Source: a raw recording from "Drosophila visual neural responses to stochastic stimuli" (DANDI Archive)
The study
The authors alter ion channel expression in single neuron types of the motion-detection circuit in the optic lobe of living fruit flies, and ask how the timing of excitatory and inhibitory inputs relates to the speed tuning of motion detection. Mi4 is one of the inhibitory medulla inputs to the direction-selective T4 cells.

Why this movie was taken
It is one of many recordings made to measure the responses of individual cell types to visual stimuli. This is a female control fly with no manipulation listed; other flies in the collection carry RNAi against the calcium channel cacophony in Mi4. Mi4 neurons carry GCaMP6f (brighter when calcium rises), imaged by two-photon at 930 nm. Single fluorescence panel, shown in grey. The clip lasts 59.69 s (195 frames, each the average of 4 raw frames; about 0.31 s per frame, assuming the stated 13 Hz rate; the series header says 3 Hz). It is an excerpt from mid-session (raw frames 8545-9324 of 11369). What was shown to the fly during it is not stored. Frames appear already motion-corrected, so black margins and jumps can occur; horizontal stripes or uniform flicker are probably stray stimulus light. Smoothed by 1 px, fixed contrast, enlarged 2x; scale and orientation unknown.

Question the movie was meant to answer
Does the calcium signal of Mi4 neurons in a control fly change over time during a visual stimulus session, and if so, where and how fast?

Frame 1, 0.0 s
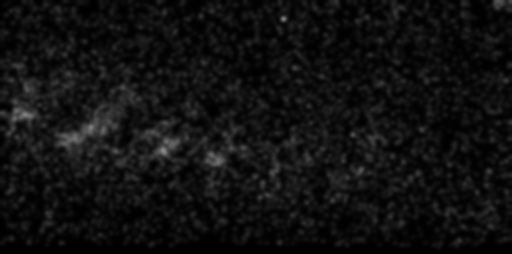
Mi4 neurons are columnar cells of the fly's medulla, about one for each point in visual space. From other work, each is GABAergic, depolarises when its point brightens and holds that response while the light lasts. Its terminals in layer M10 contact T4 dendrites on one side, where slow, sustained inhibition is thought to suppress motion in the non-preferred direction. Depolarisation opens voltage-gated calcium channels, with cacophony the main presynaptic type, and the calcium that enters triggers GABA release and binds GCaMP6f. The reporter therefore follows the drive for release more closely than voltage itself. In this control fly the channels should be intact, so the recording probes the normal timing of that inhibitory signal.

At this moment the Mi4 population sits at a low signal: a few dim patches form a broken, sloping band, strongest at one end and fading toward the other. The spacing suggests arbors in neighbouring columns within one medulla layer, probably terminals, though the layer cannot be identified here. The brighter patches could hold more calcium, express more GCaMP6f or simply lie better in the focal plane. One frame cannot separate these; only changes over time in the same arbor will reveal activity.

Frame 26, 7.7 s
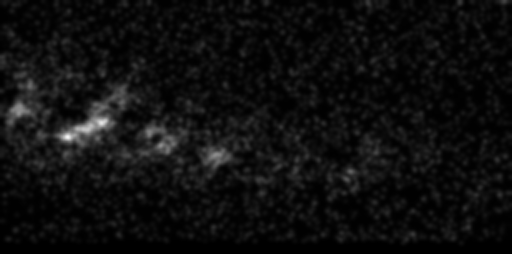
Calcium is probably rising in one Mi4 arbor, or a pair of touching ones: the elongated patch near the bright end of the band. After a small rise at about 1 s that had faded by 2.5 s, it stays near its resting level to about 6.2 s. It then brightens in a steady ramp to roughly twice that level at 7.7 s, so the rise has taken about a second and a half and has not yet levelled. The next two arbors along the band rise as well, but less, to about one and a half times rest. The farther of the two, a compact arbor, starts slightly earlier, near 6 s, and dips again by 7.4 s.

A rise that is strongest in one arbor fits Mi4's columnar wiring, since each cell answers to light at its own point in space, while weaker company in neighbours would suit a brightening wider than one column. The likely sequence is brightening, depolarisation, calcium entry and more GABA release, but the stimulus is unknown. A small focus shift could also brighten these arbors. Because the peak is in the latest frame, whether calcium holds, as expected for a sustained cell, remains open.

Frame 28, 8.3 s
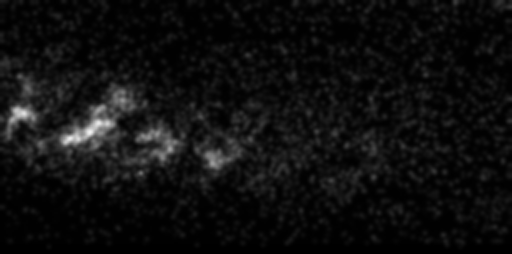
Calcium in the elongated Mi4 arbor climbs further and then pauses at a high level: it gains about another quarter by 8.0 s, reaching some two and a half times rest, and is unchanged at 8.3 s. The hold itself is therefore only one frame old. GCaMP6f usually decays over a few hundred milliseconds, so a brief calcium pulse and continued entry with ongoing GABA release cannot yet be told apart, though a rise lasting some two seconds already argues for more than one short burst of entry.

The signal is also shared more widely. The arbor at the near end of the band and the next one on the other side of the elongated arbor both brighten, mostly within the last 0.3 s, and the compact arbor beyond is about one and a half times its resting level, while the faint far end has not joined in. Several neighbouring columns may be receiving the same brightening, some slightly later. However, these arbors also changed outline, the near one becoming arched, so a small focus shift may explain part of the rise.

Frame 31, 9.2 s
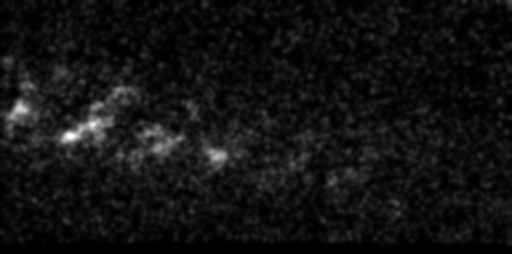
Calcium in the elongated Mi4 arbor stays raised through 8.6 s and then probably begins to ease. The arbor is still bright along its length at 8.6 s and a little dimmer at 8.9 s. By 9.2 s its middle and the end farther along the band have weakened, while the end nearer the start of the band remains bright. The elevation has now outlasted the few hundred milliseconds over which GCaMP6f usually decays, which strengthens the case for continued calcium entry, and so sustained GABA release, rather than one brief pulse.

The rise has become a shared one. The next arbor along and the compact arbor beyond it stay at about twice their resting level, the compact one peaking at 8.9 s, and even the faint far end lifts briefly at that moment. The near arbor peaks at 8.6 to 8.9 s and drops by 9.2 s. A brightening that covers several columns, each answering with its own strength and timing, would give this pattern. The elongated arbor keeps nearly the same width as it brightens, which makes a change of focus an unlikely main cause, although it may shape the small differences between frames.

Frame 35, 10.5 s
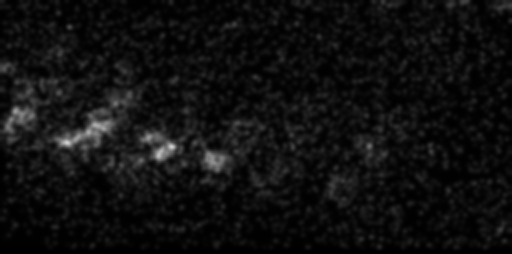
Calcium in the elongated Mi4 arbor is probably falling back, as its drive weakens and pumps and buffers clear what entered earlier. The end that was still bright at 9.2 s dims by 9.5 s, and the whole arbor is weaker by 10.2 s. At 10.5 s it shows no further clear loss and remains above its resting level. The strongly raised period therefore lasted roughly two and a half seconds. The fading is slower than GCaMP6f decay alone usually allows, so calcium entry, and with it GABA release, probably tapered rather than stopping at once.

The late fall of the near end fits two touching terminals losing drive slightly apart, though only by a few tenths of a second. The near arbor also weakens by 10.5 s, but the next two along the band hold at nearly twice their resting level, so activity is outlasting the elongated arbor's peak in these columns. Different columns losing their drive at different times would explain this. The unevenness argues against bleaching or a uniform dimming, but outlines keep shifting, so a tilt in focus remains possible.

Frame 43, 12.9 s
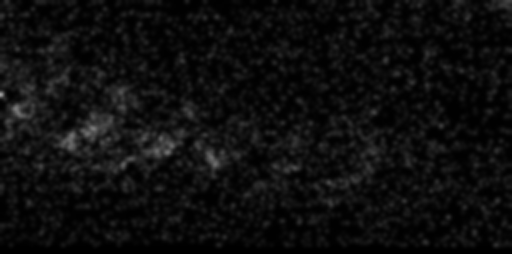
Calcium now falls across several Mi4 columns together, ending a rise that they had shared. The elongated arbor and the next two along the band are still raised at 10.8 s, but all three have lost about a third of their signal by 11.4 s. They then stay low with flicker, and the elongated arbor ends dimmer still, at its resting level, by 12.9 s. A drop within about 0.6 s is compatible with calcium entry falling and GCaMP6f unbinding, so GABA release has probably eased too. The next two arbors had been up for about five seconds, longer than the elongated arbor's peak, so the columns differ more in how long they were driven than in when they stopped. Because each column views its own point, a shared end could mean that a wide area darkened.

A focus shift could contribute, since the arbors also look more diffuse at 12.9 s, but the signals settle where they stood before the rise, as an ended response would. The elongated arbor now shows a weak gap between two patches, which modestly supports two touching terminals, though noise at this low signal could also break it up.

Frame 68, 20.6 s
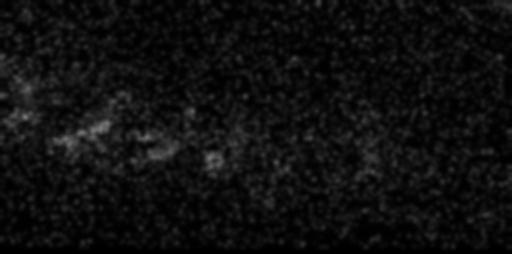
Mi4 calcium stays mostly low over these eight seconds, with no held rise like the one in the elongated arbor between about 7 and 9 s. The clearest fluctuation is shared and short: all the arbors along the bright part of the band are weak at 15.4 s, brighten together by about half at 16.6 s, and are mostly back down by 17.5 s. The tissue is displaced over the same second and returns as the signal falls, so movement into a slightly different plane is the simplest explanation. A brief, weak brightening seen by neighbouring Mi4 cells, with a small rise in GABA release, cannot be excluded.

The lack of a steady decline after 12.9 s in the elongated arbor argues against bleaching as the main cause of the earlier shared fall. The arbors also regain narrower outlines at times without a lasting rise, so lost focus alone probably does not explain it, and lower calcium remains plausible. The gap in the elongated arbor closes by 16.6 s and only weakly reappears, so it is poor evidence for two terminals.

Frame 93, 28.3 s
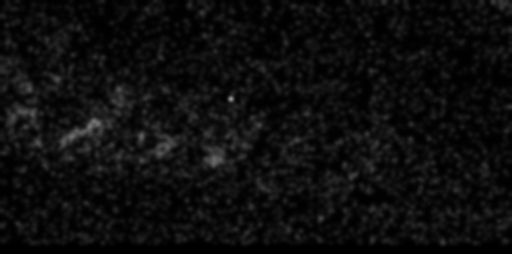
Mi4 calcium stays low to moderate across the band, and no arbor repeats the strong, held rise seen in the elongated arbor at 7-9 s. The best candidate for local activity is the compact arbor two places farther along. It is diffuse at 21.8 s, brighter by 24.6 s, strongest at 25.8 s, still fairly bright at 27.1 s and weaker by 28.3 s. The elongated arbor is no brighter at 25.8 s than at 24.6 s, and the arbor between them stays faint, so a uniform brightness change does not explain the compact arbor's peak.

One column may have received a modest brightening of its own, with calcium entry and GABA release raised for two or three seconds. That slow course would suit a sustained cell, but the rise is small, and the arbor also became more compact, so tissue shifting into focus could produce it. The elongated arbor fluctuates without a trend and is still visible at 28.3 s, which again argues against strong bleaching.

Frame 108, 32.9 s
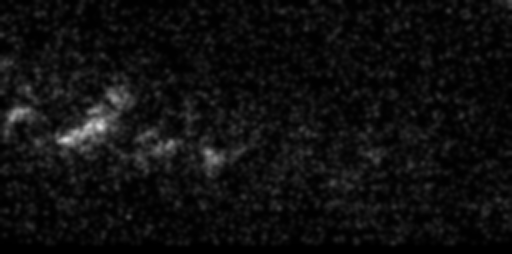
Calcium in the elongated Mi4 arbor is climbing again, in the clearest rise since the one at about 7-9 s. The arbor flickers at a low level until 31.4 s, brightens along its length by 32.0 s and is stronger still at 32.9 s. The near arbor and the patch just beyond the elongated arbor's other end stay weak at 32.0 s and brighten only by 32.9 s. The compact arbor farther along changes little, and the faint far end does not join.

The same arbor leading, with the near one following and again becoming arched, resembles the earlier episode and makes chance flicker unlikely. A repeated brightening could have reached this column first and then its neighbours, or driven them more weakly, with calcium entry and GABA release rising in turn. A recurring focus shift could also restore the same outlines, but the compact arbor's steadiness argues against a uniform one. The peak is in the latest frame, so whether the calcium will hold is unknown.

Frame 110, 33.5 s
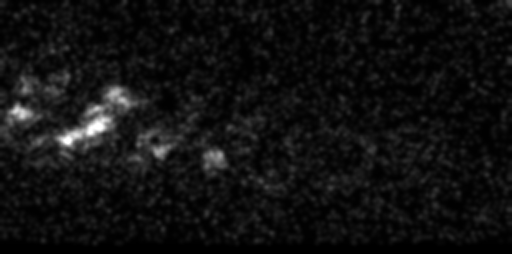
Calcium in the elongated Mi4 arbor holds at 33.2 s and then climbs again, reaching its highest level of this episode at 33.5 s. The arbor has now been raised for about 1.5 s since 32.0 s. Because the signal is still growing, a single brief calcium pulse is unlikely, and continued calcium entry with rising GABA release fits better. It is strongest in two patches joined by a dimmer bridge, which could be two touching terminals or two swellings of one.

The near arbor and the patch beyond the elongated arbor's other end also brighten, mostly in the last 0.3 s, and the next two arbors along the band begin a smaller rise. Neighbouring columns may therefore be receiving stronger drive together, about a second after the elongated arbor started, so that arbor leads the onset even though the steep part of the rise is shared. The near arbor spreads at 33.2 s and is a compact patch at 33.5 s, so tissue movement may contribute to its outline. The faint far end stays out, which argues against uniform brightening.

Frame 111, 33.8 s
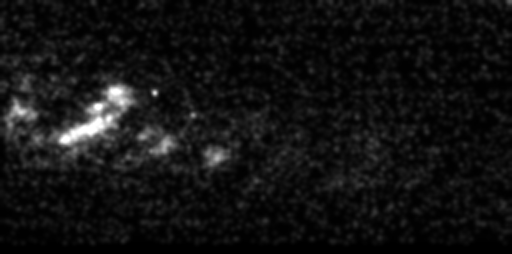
Calcium in the elongated Mi4 arbor is still climbing about 1.8 s after this episode began, so its drive has probably not yet weakened. The dimmer bridge seen at 33.5 s has filled in, leaving the arbor bright along almost its whole length. Continued calcium entry would explain this and would keep GABA release high. The filled bridge also weakens the bridge as evidence for two separate terminals, since one continuous process would look the same.

The rise is shared by the neighbours but graded. The patch beyond the arbor's other end and the small patch beside it gain most, by more than half in 0.3 s. The near arbor gains a little more signal as it spreads, and the next arbor along reaches about twice its resting level, while the compact arbor beyond it rises modestly and the far end stays flat. Several adjoining columns may be receiving one brightening, strongest at the elongated arbor. A uniform gain in light cannot explain such unequal changes. A small focus shift could alter the outlines, but would not easily produce this gradient.

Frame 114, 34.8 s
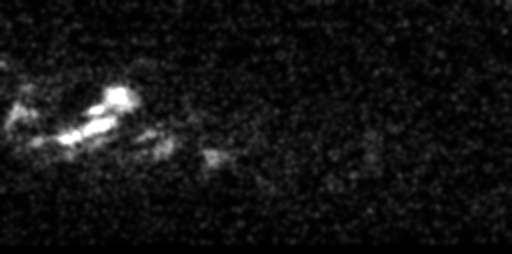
Calcium in the elongated Mi4 arbor stays high, now about 2.8 s after this episode began and already longer than the roughly two-second hold at 7-9 s. A brief calcium pulse would probably have decayed by now, so continued calcium entry and ongoing GABA release remain the better explanation, as expected of a sustained cell. About half of the arbor's core is at the display's ceiling, so a plateau and a slow further rise are hard to tell apart.

The patch beyond its other end keeps gaining signal through 34.2 and 34.5 s and is strongest and broadest at 34.8 s. The small patch beside it softens at 34.2 s, then recovers and strengthens. They may belong to a neighbouring column, or to another branch of the same one, whose calcium builds more slowly. The near arbor and the next one along now hold at about two and a half times rest, and the compact arbor beyond at more than one and a half times, so the sustained state spans several columns in graded form. A narrow gap reopens in the elongated arbor, leaving one or two terminals unresolved; shifting focus could contribute to this.

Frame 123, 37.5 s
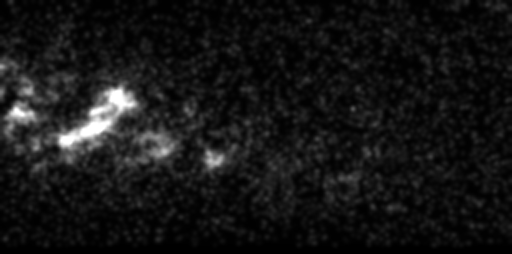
Calcium in the elongated Mi4 arbor is still high about 5.5 s after this episode began, well over twice the hold at 7-9 s. It peaks again at 35.1 s, dips by 35.7 s, then partly recovers and remains bright at 37.5 s. GCaMP6f decay alone could not carry a brief pulse this far, so continued calcium entry, and with it GABA release, is the likely cause, as expected of a sustained cell. A steady focus offset could also hold the signal up.

The patch beyond its end is strongest at 35.1 s and dips at 35.7 s too. It recovers only in part, so its drive may be easing slightly. At 36.3 and 37.5 s a thin bright bridge links it to the elongated arbor. The two may therefore belong to one branched terminal, although touching cells could look the same. The near arbor, the next one along and the compact arbor do the opposite: they creep upward, and by 37.5 s stand at about three, three and two times rest. Their columns may be receiving drive that builds as the elongated arbor's has levelled, and a uniform change in light or focus would not split the arbors this way.

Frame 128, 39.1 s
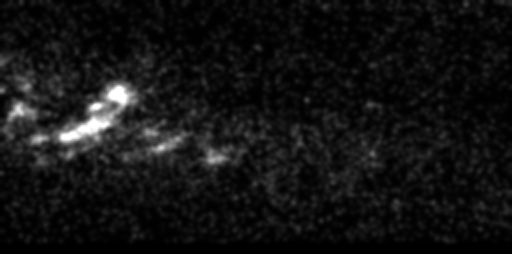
Calcium in the elongated Mi4 arbor holds, now about 7 s after the rise began at 32.0 s. The arbor looks beaded at 38.2 s, but its total signal does not fall, and it is bright along its length at 38.5 and 39.1 s. The long plateau strengthens the case for continued calcium entry and ongoing GABA release, as expected of a sustained cell, although the display ceiling could hide a slow decline and a steady focus offset is not excluded.

The patch beyond its end also holds. The thin curved bridge between them is visible again at 38.5 and 39.1 s, which modestly favours one branched terminal over touching neighbours. The neighbours, by contrast, reach their peak and start to ease. The near arbor declines after 38.2 s, the next arbor along, now streak-like, drops over the same interval, and the compact arbor falls after 38.5 s. Calcium entry in those columns is probably weakening while the elongated arbor's persists. A tissue shift may alter the outlines, but a shared decline over about a second suggests waning drive.

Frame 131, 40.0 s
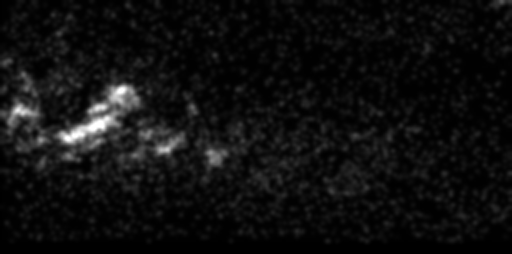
Calcium is probably starting to fall in the patch beyond the elongated Mi4 arbor's end. The patch is bright and solid at 39.1 s, slightly reduced at 39.4 s, broken into separate spots at 39.7 s and about a quarter dimmer at 40.0 s. The elongated arbor is still bright along its length at 39.4 s and then loses only about a tenth, so it stays high about 8 s after the rise began. Calcium entry, and with it GABA release, may therefore be easing in the patch before the elongated arbor, as pumps and buffers clear what entered earlier, although the display ceiling may hide the start of the elongated arbor's fall.

The next arbor and the compact arbor along the band drift lower too, continuing the decline begun after 38.5 s, while the near arbor pauses in its decline. This uneven easing argues against uniform dimming. The patch also spreads as it fades, so a local focus shift could contribute. The curved bridge is largely lost after 39.1 s, and the two parts now diverge, which weakens my case for one branched terminal, although branches of one cell can also differ in calcium. Less than a second of decline does not yet establish the end of the episode.

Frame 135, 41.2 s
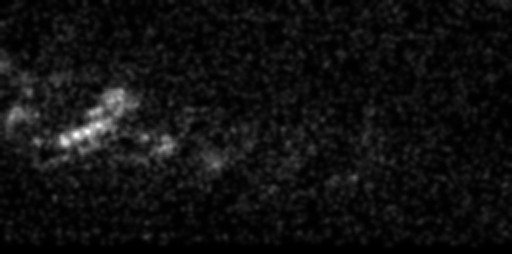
Calcium is now falling across the active Mi4 arbors, about 9 s after the rise began. The elongated arbor is still bright along its length at 40.6 s, slightly weaker at 40.9 s and clearly dimmer at 41.2 s, reduced to a row of small beads. The neighbours are further along. The compact arbor is back near its resting level by 41.2 s, the near and next arbors have lost much of their gain, and the patch beyond the elongated arbor's end has fallen to about half its peak after a brief pause at 40.6 s. A shared loss of drive, with less calcium entry and GABA release, would fit, as in the fall after 10.8 s.

The patch falls about half a second ahead of the elongated arbor, and the farther columns earlier still, so the activity is contracting toward the arbor where it began. The weakest-driven columns may simply drop out first as the drive wanes. The beads stay crisp, which argues against simple blur, but a faint thin process appears beside the arbor, so the focal plane may have shifted a little.

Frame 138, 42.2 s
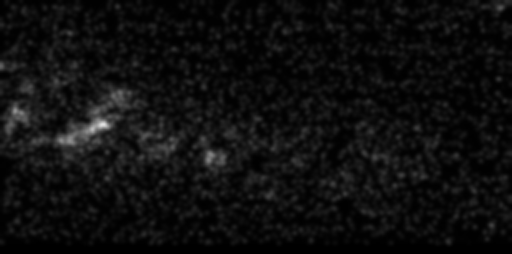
Calcium in the elongated Mi4 arbor keeps falling, which makes it likely that the long episode is ending about 10 s after it began. The arbor is still fairly bright at 41.5 s, weaker at 41.8 s and dimmer again at 42.2 s, although it remains above its resting level. The patch beyond its end fades alongside it to a faint haze. A decline over more than a second is slower than GCaMP6f decay alone usually allows, so calcium entry, and with it GABA release, is probably tapering, as after 9 s.

The neighbours have already finished or nearly so. The next arbor along is at rest by 41.8 s, the near arbor eases to slightly above its own resting level, and the compact arbor stays at baseline, its sharper spot at 42.2 s bringing no real gain. The elongated arbor is therefore the last to switch off, having been the first to switch on. The arbors settle at their earlier levels, which argues against bleaching. The elongated arbor now stays brightest at the end next to the patch, the reverse of 9.2 s, which gives no support to a fixed order of fading between two terminals.

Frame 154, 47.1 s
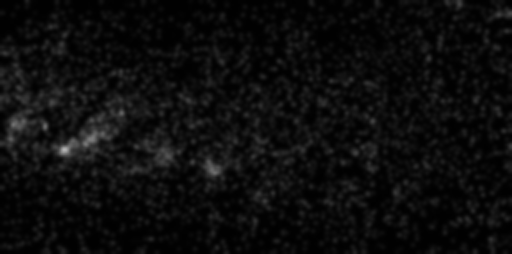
The long calcium episode in the elongated Mi4 arbor has ended, about 11 s after it began. The arbor drops sharply by 42.5 s, is close to its resting level by 43.4 s, and then stays low, at its faintest around 45.5 s. Most of the loss thus came between about 40 and 42.5 s, and the low level has since lasted over three seconds. Calcium entry has probably returned to near baseline, and GABA release onto T4 cells with it. The patch beyond its end remains only a haze.

The arbor's near end regains a bright bead at times between 46.2 and 47.1 s, but this is weak and no new rise is established. At 47.1 s the arbors along the band are displaced together, so the tissue has moved, and a focus change may have sharpened that bead and the compact arbor. The near and next arbors are also back at rest, and the elongated arbor's signal settles at the level it had before the episode, so bleaching is unlikely to explain its loss.

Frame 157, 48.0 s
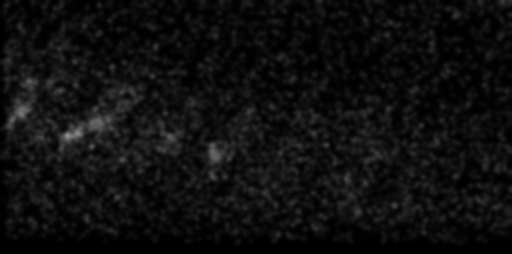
Mi4 calcium stays low in the elongated arbor, so the end of the long episode still stands, and with it the inference that GABA release is back near baseline. The bright bead at the arbor's near end, seen at 47.1 s, is joined by a second spot at 47.4 s and has merged into a more even, modest signal by 47.7 to 48.0 s. The bead was therefore probably flicker or a brief change in focus, not the start of a new rise.

The tissue is still moving: the arbors drift back and then overshoot in the opposite direction by 48.0 s. Over the same second the near arbor changes from an arch to a slanted streak, and the compact arbor farther along changes outline. Both brighten slightly at 47.4 to 47.7 s and have lost that gain by 48.0 s. These changes follow the movement and probably reflect a slightly different plane through the same terminals, perhaps because the fly moved, so small brightness differences here are weak evidence of changing calcium.

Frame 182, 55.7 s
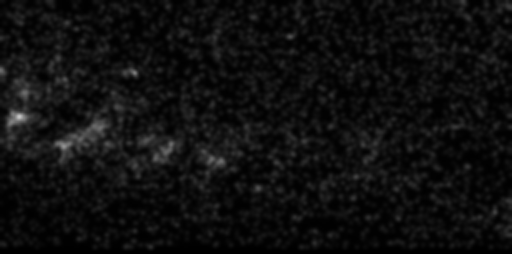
Mi4 calcium stays near its low level in the elongated arbor for these eight seconds, so calcium entry and GABA release there have probably remained close to baseline since the long episode ended. Two bright spots appear in the arbor at 51.7 s but have softened by 53.2 s, a change no larger than its usual flicker. The patch beyond its end stays a haze. The lack of further decline again argues against bleaching as the cause of the fall between about 40 and 42.5 s.

The one candidate for new activity is the near arbor, weak from 49.2 to 54.5 s and then bright and compact at 55.7 s, without a matching rise in the elongated arbor. Its column may have received a brightening of its own, unlike the earlier episodes, which several columns shared. However, the tissue is slightly displaced at 55.4 to 55.7 s, a small separate spot also appears and the elongated arbor changes outline, so a focus shift is just as plausible until the rise is seen to hold.

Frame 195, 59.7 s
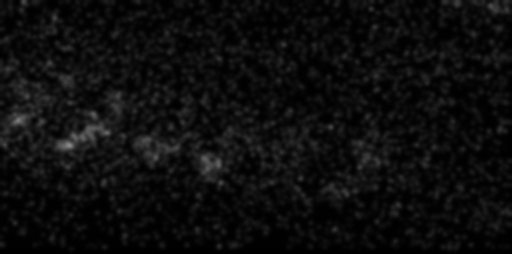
Mi4 calcium ends the clip near its low level, and the near arbor's rise at 55.7 s did not become a held response. That arbor has lost most of its gain by 56.3 s, is weaker by 56.9 s and faint by 58.5 s, so it gives little evidence of sustained drive or GABA release. A brief calcium rise remains possible, but the small separate spot seen with it is already gone at 56.3 s, which suits a passing focus change or noise. The elongated arbor flickers between beaded and continuous forms at a modest level without a lasting rise, and the compact arbor broadens at 59.7 s without clear gain.

Over the minute, the clearest signals were two episodes shared by several neighbouring arbors. Both were centred on the elongated arbor, rose over about two seconds, stayed above half-height there for roughly two and a half and then eight seconds, and fell over two to three. That slow, columnar behaviour fits sustained Mi4 inhibition, but without the stimulus record, and with tissue movement, a visual cause is not established.

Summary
Mi4 neurons are columnar GABAergic cells that contact the base of T4 dendrites (PMC5435463). From other work, each responds when its point in space brightens and holds that response without decay, acting on the side where motion in the non-preferred direction is suppressed (PMC7069908). Calcium entering through voltage-gated channels drives GABA release and brightens GCaMP6f, so the signal indicates drive for release rather than release itself.

The arbors, probably terminals in neighbouring columns, began at low calcium. The elongated arbor's calcium ramped up from about 6.2 to 8.0 s and had fallen to half by 9.7 s. The near arbor rose with it, and the next and compact arbors stayed at about twice rest until about 11 s. All then stayed mostly low. From 32.0 s the same arbor led a second rise, reached a plateau by about 34 s and held it until about 39.5 s. The patch beyond its end joined strongly, and the near, next and compact arbors held smaller rises that peaked near 38 s. These neighbours eased first, and the elongated arbor fell mainly between 40 and 42.5 s. Calcium stayed near baseline to 59.7 s. The tissue moved, notably near 16.6 and 47 s, so small changes are uncertain.

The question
This movie answers it partly. The Mi4 signal clearly changes over time, in two episodes that span several arbors with graded strength. In the first, the elongated arbor, its patch and the near and next arbors reached about two to two and a half times rest, and the compact arbor about twice. In the second, the elongated arbor reached about four times rest or more and the patch about eight, against almost three for the near and next arbors, under two for the compact arbor and almost no change at the far end. Rises took about two seconds, half-height durations in the elongated arbor were about two and a half and eight seconds, and falls took two to three. Return to the earlier level argues against bleaching, and graded changes argue against uniform light. The elongated arbor kept nearly the same width as it brightened in the first episode and early in the second, so focus shifts are an unlikely main cause, though not excluded. Display saturation hides the plateau's true height, and without a stimulus record no visual cause or response latency can be assigned.

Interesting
The same arbor was most active twice, for about two and a half and eight seconds. It may have followed stimuli of different length, or its drive may vary with the fly's state. I am fairly sure of the difference in duration, but not of its cause. Repeating light steps of known length while tracking behaviour and focus would test this.

The second episode was far stronger at the elongated arbor and patch, yet the near, next and compact arbors rose about as much as in the first. They also outlasted or matched it in the first episode and eased before it in the second. The stimuli may have differed in size, position or path, or a surround may have limited the neighbours. The contrast is clear, but the cause is a guess. Mapping receptive fields, then varying spot size and position, would separate these. Single-cell labelling would show whether arbor and patch belong to one cell.

Calcium fell over two to three seconds, slower than GCaMP6f decay usually allows. Voltage or calcium entry may taper, or clearance may be slow; focus drift could also contribute. I am moderately confident. Voltage and calcium imaging after an abrupt light-off, with a calcium-independent reference label, would distinguish them.

